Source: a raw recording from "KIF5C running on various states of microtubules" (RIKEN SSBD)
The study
Cell-free experiments on whether and how binding of kinesin-1 (KIF5C) affects the lattice spacing of GDP microtubules. Despite the project title, this is not a motility assay.

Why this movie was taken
It belongs to a before/after comparison in which monomeric KIF5C (K351) is added to GDP microtubules in a flow chamber and later washed out. It is the third of four successive acquisitions of one field (not independent replicates), begun 18 min 4 s after the first, pre-wash one. Grey is the microtubule speckle channel: microtubules sparsely labelled with DY-647, grown from DY-647-labelled seeds anchored to glass by biotin-avidin; bright short segments are inferred to be seeds. Kinesin is not the label here. Fluorescence, inferred to be TIRF; single panel, 512 x 512 pixels, 0.06 µm per pixel (about 31 µm across). 50 frames about 5 s apart, 0 to 244.4 s, 50 ms exposures. The wash time, KIF5C concentration, nucleotide, protein source and microtubule polarity are unknown. The stage visited other positions between frames and frames are not registered, so whole-field shifts may be stage error. Smoothed by 1 pixel, gamma 0.65; contrast is set for this clip alone, so brightness cannot be compared between clips.

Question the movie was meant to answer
After KIF5C washout, do the positions and spacing of speckles along GDP microtubules, or microtubule length, change over time or stay the same?

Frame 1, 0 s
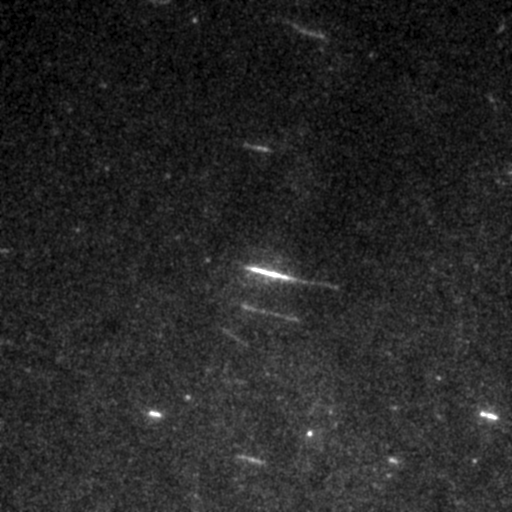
This flow chamber holds microtubules, hollow polymers of αβ-tubulin dimers, grown from biotinylated seeds anchored to the glass. Tubulin normally hydrolyses its GTP after assembly, leaving a GDP lattice whose dimers pack about 2% more closely than in GTP-like (GMPCPP) lattices. In other work, static kinesin-1 binding lengthened GDP microtubules by about 1.6 Å per dimer, also roughly 2% [PMC10022682]. Here monomeric K351 has been added and then washed out, so the test is whether the lattice shortens again, keeps its spacing or falls apart. Sparse DY-647 tubulins locked in the wall act as fiducials: a uniform lattice change would shift each one in proportion to its distance from the anchor.

At this first post-wash time point, intact polymer remains. One intense segment about 2.5 µm long, probably a seed or overlapping seeds, continues into a dim, sparsely labelled extension about 2.9 µm long, and a neighbouring microtubule spans about 3.7 µm. Beyond it lie a short tilted filament and, below that, a fainter streak just under 1 µm long. Most filaments lie nearly parallel, probably aligned by flow. Short bright segments elsewhere may be seeds with little or no visible extension. A 2% change over 3 µm is only 60 nm, so a subtle relaxation would escape the eye. One frame cannot show whether any occurred, and kinesin itself is unseen.

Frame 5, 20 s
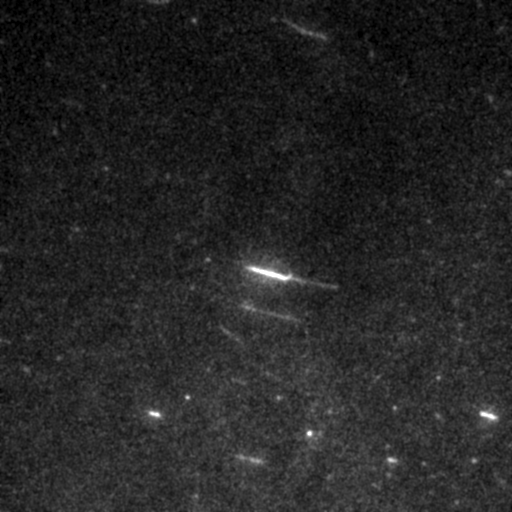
The surviving GDP lattice holds its length over these 20 s, but one short microtubule is lost. The filament above the bright seed, about 1.7 µm long, is dimmer and perhaps slightly shorter at 5 s and gone by 10 s, while its neighbours stay in place. So abrupt a loss, confined to one filament, argues against a stage shift or gradual bleaching. It may have detached from the glass, dimming as it rose out of the evanescent field, or depolymerised. GDP microtubules without a stabilising cap can shrink at 10 µm/min or more, enough to erase it in this time, but no clearly receding end was caught.

The dim extension from the bright seed and its 3.7 µm neighbour keep the same ends, with no visible contraction. At the seed's junction with the extension, a small bright spot about 0.2 µm off the axis appears abruptly at 15 s and is still there at 20 s. Signal is added there with little matching loss nearby, so a short piece of polymer has probably landed, or an overlapping seed's end has come down onto the glass.

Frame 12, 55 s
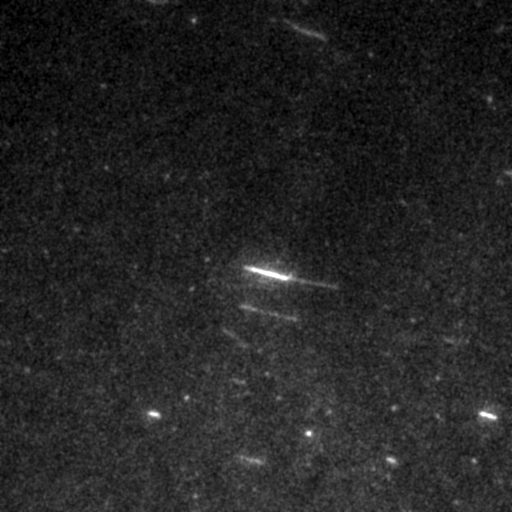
The remaining microtubules are stable over these 35 s. The dim extension from the bright seed still ends about 2.9 µm beyond it, and its neighbour keeps its 3.7 µm length, apart from a small shift that the seeds partly share. At 10 µm/min, an uncapped GDP extension this long would vanish in under 20 s, so something is probably protecting these ends: a stabilising cap, buffer conditions or residual kinesin. In other work, uncapped GDP microtubules held on a kinesin-1 surface without ATP shrank about 60 times more slowly [PMC3921467], but K351 is unseen here. The faint speckles show no clear convergence, though a 2% change would be hard to see.

The tilted short filament below the neighbour keeps its place to within about 0.1 µm, and the faint streak beneath it stays at one spot, so both are held somewhere along their length. The spot at the seed junction also persists, flickering but never returning to its earlier level, which favours an attached piece of polymer. A faint short streak well to the right appears at 50 s and is still there at 55 s, probably polymer dipping close to the glass rather than growth.

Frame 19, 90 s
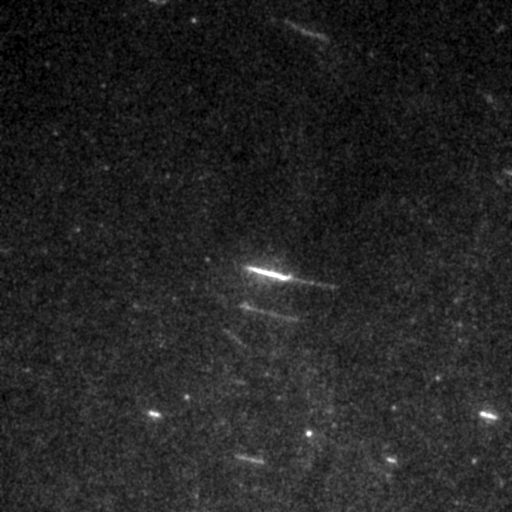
The microtubules that survived the wash are holding steady, neither shrinking nor visibly contracting. The dim extension still ends about 2.9 µm beyond the bright seed, and its neighbour stays near 3.7 µm. Their ends wander by only a pixel or two, with no consistent direction. Continued survival strengthens the case that these ends are protected, though the movie cannot separate a cap or buffer effect from residual K351. The few faint speckles cannot be tracked well enough to exclude a 2% spacing change, or one completed before this clip began.

The faint streak to the right is gone by 60 s, so it was probably a polymer passing briefly through the evanescent field, not one that settled there. The off-axis spot at the seed junction remains in place throughout, so the piece that arrived at 15 s is firmly attached. The tilted filament's lower half dims at 70-80 s and is clear again by 90 s at the same length, probably because that end is loosely held and lifts slightly from the glass, although so faint a polymer also flickers with noise.

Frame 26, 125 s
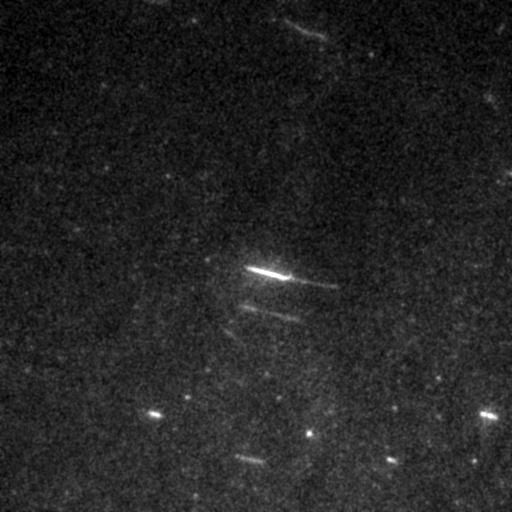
The main microtubules still keep their lattice and length, while the tilted short filament again shows less polymer near the glass at its lower end. Its full extent is about 1.9 µm; at 120 and 125 s only the upper 1.1-1.2 µm is distinct. If this were depolymerisation, losing over 0.5 µm within 5 s would be more than 6 µm/min, plausible for an unprotected GDP end, but the loss does not clearly continue to 125 s. The same half dimmed at 70-80 s and came back without any loss of length, so this loosely held filament has more likely tilted that end toward the edge of the evanescent field; its dimness makes the true end uncertain.

The seed's extension still ends about 2.9 µm out and the neighbour still spans about 3.7 µm. The neighbour looks patchier at 125 s with its ends unmoved, so this is probably noise or slight defocus rather than a break. The junction spot stays beside the seed, as expected of an attached fragment. No lattice contraction is detectable.

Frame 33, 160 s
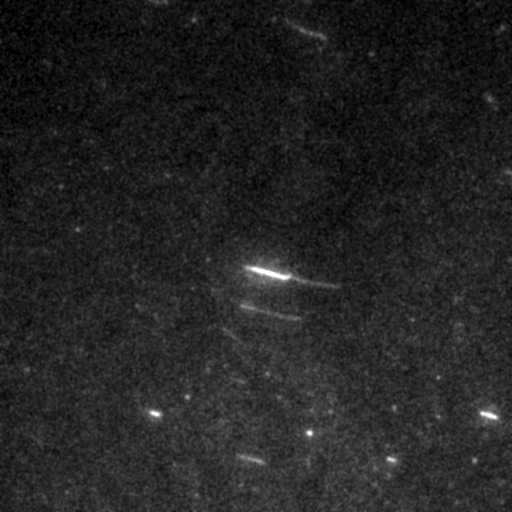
The tilted short filament shows its lower part again, spanning roughly 1.9 µm by 130-135 s and at 160 s, though the whole filament is faint at 145 s. The apparent loss at 120-125 s was therefore probably that end tilting toward the edge of the evanescent field, not depolymerisation; regrowth after the wash, to the same length, is a less likely explanation.

The main microtubules remain intact. The seed's extension still ends about 2.9 µm out, and the 3.7 µm neighbour looks continuous again with unmoved ends, so its earlier patchiness was not a break. With 160 s of stability, these ends are clearly not undergoing rapid disassembly, though what protects them is unresolved. Neither length nor the few faint speckles show detectable contraction.

The faint streak below the tilted filament, about 0.9 µm long, also keeps its place. It was nearly lost at 125 s and is plain again from 130 s, at the same position and length as before. It is therefore a short polymer that stays attached while its brightness fluctuates, neither new growth nor a fresh arrival.

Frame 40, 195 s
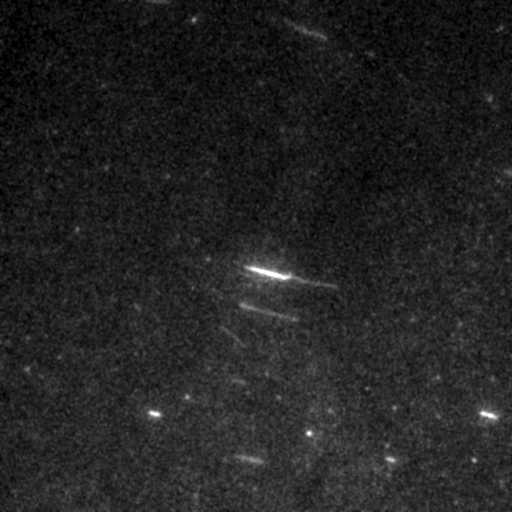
The lattice keeps its length through this interval: neither disassembly nor contraction is visible after K351 washout. The seed's extension still ends about 2.9 µm out and its neighbour spans about 3.7 µm. These ends move back and forth by about a pixel with no directional shortening. Survival to 195 s extends the evidence for protected ends without identifying the protector, and a 2% spacing change remains below what these faint speckles can reveal by eye.

The tilted filament bends. Its lower half sits roughly 50 nm to one side from about 170 to 185 s, giving a slight bow, while its upper half stays put, so the upper end is probably the better anchored one. The lower part is faint around 190 s, then visible again at 195 s at about its former length, which fits a loose end moving in the evanescent field. The faint streak below it persists, consistent with attachment. Well to the right, a dim spot appears briefly elongated at 165 and 180 s, probably a tethered fragment swivelling.

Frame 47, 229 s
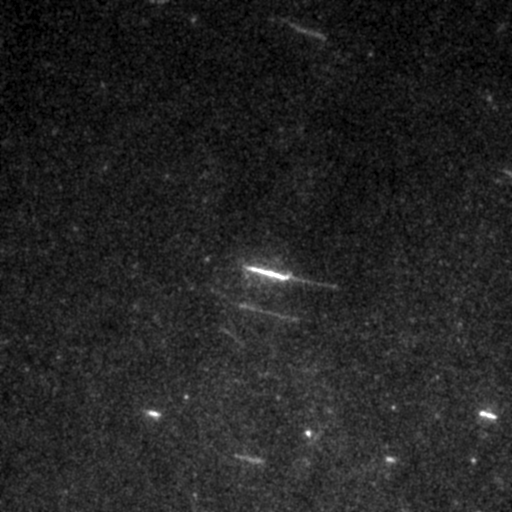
The main microtubules still neither disassemble nor measurably contract, so the post-wash lattice has been stable for almost 230 s. The seed's extension ends about 2.9 µm out, the neighbour spans about 3.7 µm, and both keep their ends within the earlier pixel-scale wander. This does not distinguish a spacing that never changed from one that relaxed before this clip.

Loosely held polymer keeps moving. The tilted filament's lower part fades and returns, and by 229 s it looks slightly bowed at nearly its earlier length, fitting thermal bending with one end less firmly held. The faint streak below it fluctuates, clear at 224 s and only just detectable at 229 s, always at the same place, so it is still attached. Both polymers are now dimmer than at the start, by more than the neighbour's slight fading, which could mean that they are riding slightly higher above the glass or slowly losing labelled tubulin.

At 229 s a very faint streak lies just beyond the neighbour's seed-side end. It is probably sparsely labelled polymer dipping into the evanescent field; one frame cannot establish growth.

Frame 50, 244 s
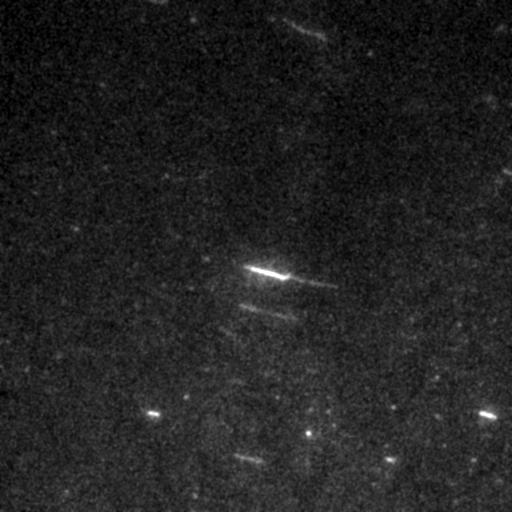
The main microtubules finish the clip with no detectable disassembly or contraction. At 244 s the seed's extension still ends about 2.9 µm out, and its neighbour spans about 3.6-3.7 µm; its far end is blurrier but within its usual wander. Visible lengths are therefore stable for four minutes after K351 washout, apart from the early loss of one short filament. The extension's end, averaged over 50 s periods, stays within about 30 nm, whereas a 2% contraction would pull it in by about 57 nm; so contraction of that size during the clip is unlikely for this microtubule. A smaller change, or one completed before this clip, remains untested, as does residual K351.

Loosely held polymer still moves. The tilted filament is faint at 234 s, nearly full length at 239 s and faint again at 244 s, most distinct in its upper part, consistent with its lower end lifting once more. The streak below it remains weakly visible. The faint streak beyond the neighbour's seed-side end does not persist, arguing against growth there. The microtubule near the top ends with the same gentle bow, about 0.1 µm deep, that it had at the start. A shape this constant points to fixed attachments or built-in curvature, not thermal bending.

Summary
These microtubules are mostly GDP-tubulin polymers extending from glass-anchored seeds, with DY-647 tubulins locked in the wall as position markers. Without a cap or other stabiliser, GDP ends normally shrink within seconds. In other work, static kinesin-1 binding lengthened GDP microtubules by about 2% [PMC10022682] and a kinesin-1 surface without ATP slowed their shrinkage about 60-fold [PMC3921467]; here K351 had been added and washed out.

One filament, about 1.7 µm long, dimmed at 5 s and was gone by 10 s, through detachment or depolymerisation; it had been in the same place in the pre-wash clip. At 15 s a small piece of polymer settled beside the bright seed's junction and stayed. The main microtubules persisted to 244 s: the bright seed's extension ended about 2.9 µm out and its neighbour stayed near 3.7 µm. Something probably protected these ends. Even the slowed shrinkage on a kinesin surface, about 2.7 nm/s for fission yeast tubulin [PMC3921467], would have removed about 0.65 µm in this time and none was lost, so a stabilising cap seems likelier than residual K351 alone. The tilted filament's loose lower end bent and dimmed repeatedly without lasting loss of length.

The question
The movie answers partly. Visible length stays the same for the surviving microtubules. The exception is the filament present at 0 s and gone by 10 s. Spacing between speckles is not resolved, because the few faint speckles cannot be followed singly. Taking the bright seed as the anchor, the extension's end changed by +39 ± 31 nm over the clip, where a 2% contraction would give about -57 nm. The neighbour's length changed by -31 ± 41 nm, too uncertain to add much. The clip therefore excludes rapid disassembly and makes a 2% contraction during these four minutes unlikely for one microtubule; it does not exclude a smaller relaxation, nor one completed before it began. Subpixel speckle tracking across the pre-wash and post-wash clips is needed.

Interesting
1. The microtubule near the top keeps a bow of about 0.11 µm over 2.7 µm throughout, and about the same in the pre-wash clip some 18 min earlier. So steady a bend suggests fixed attachments or built-in curvature rather than thermal motion or a softened lattice. Moderate confidence. Test: image the same filament before attachment or after release from the glass.

2. The tilted filament and the streak below it stay in one place from 0 to 244 s, yet lose roughly a third of their signal, while the neighbour and the top microtubule lose about a tenth. Bleaching alone should dim them alike, so they may be lifting slightly or losing labelled tubulin. Low to moderate confidence. Test: alternate TIRF with epifluorescence.

3. The neighbour measures about 3.60 µm early in the pre-wash clip, 3.67 µm later in it, after the background rises abruptly at about 50 s, and 3.70 µm here. That could be a lattice lengthened by K351 and not relaxed after the wash, but two other short filaments did not lengthen, and changed contrast at the ends could mimic it. Low confidence, from one microtubule. Test: speckle tracking on many microtubules with labelled K351.

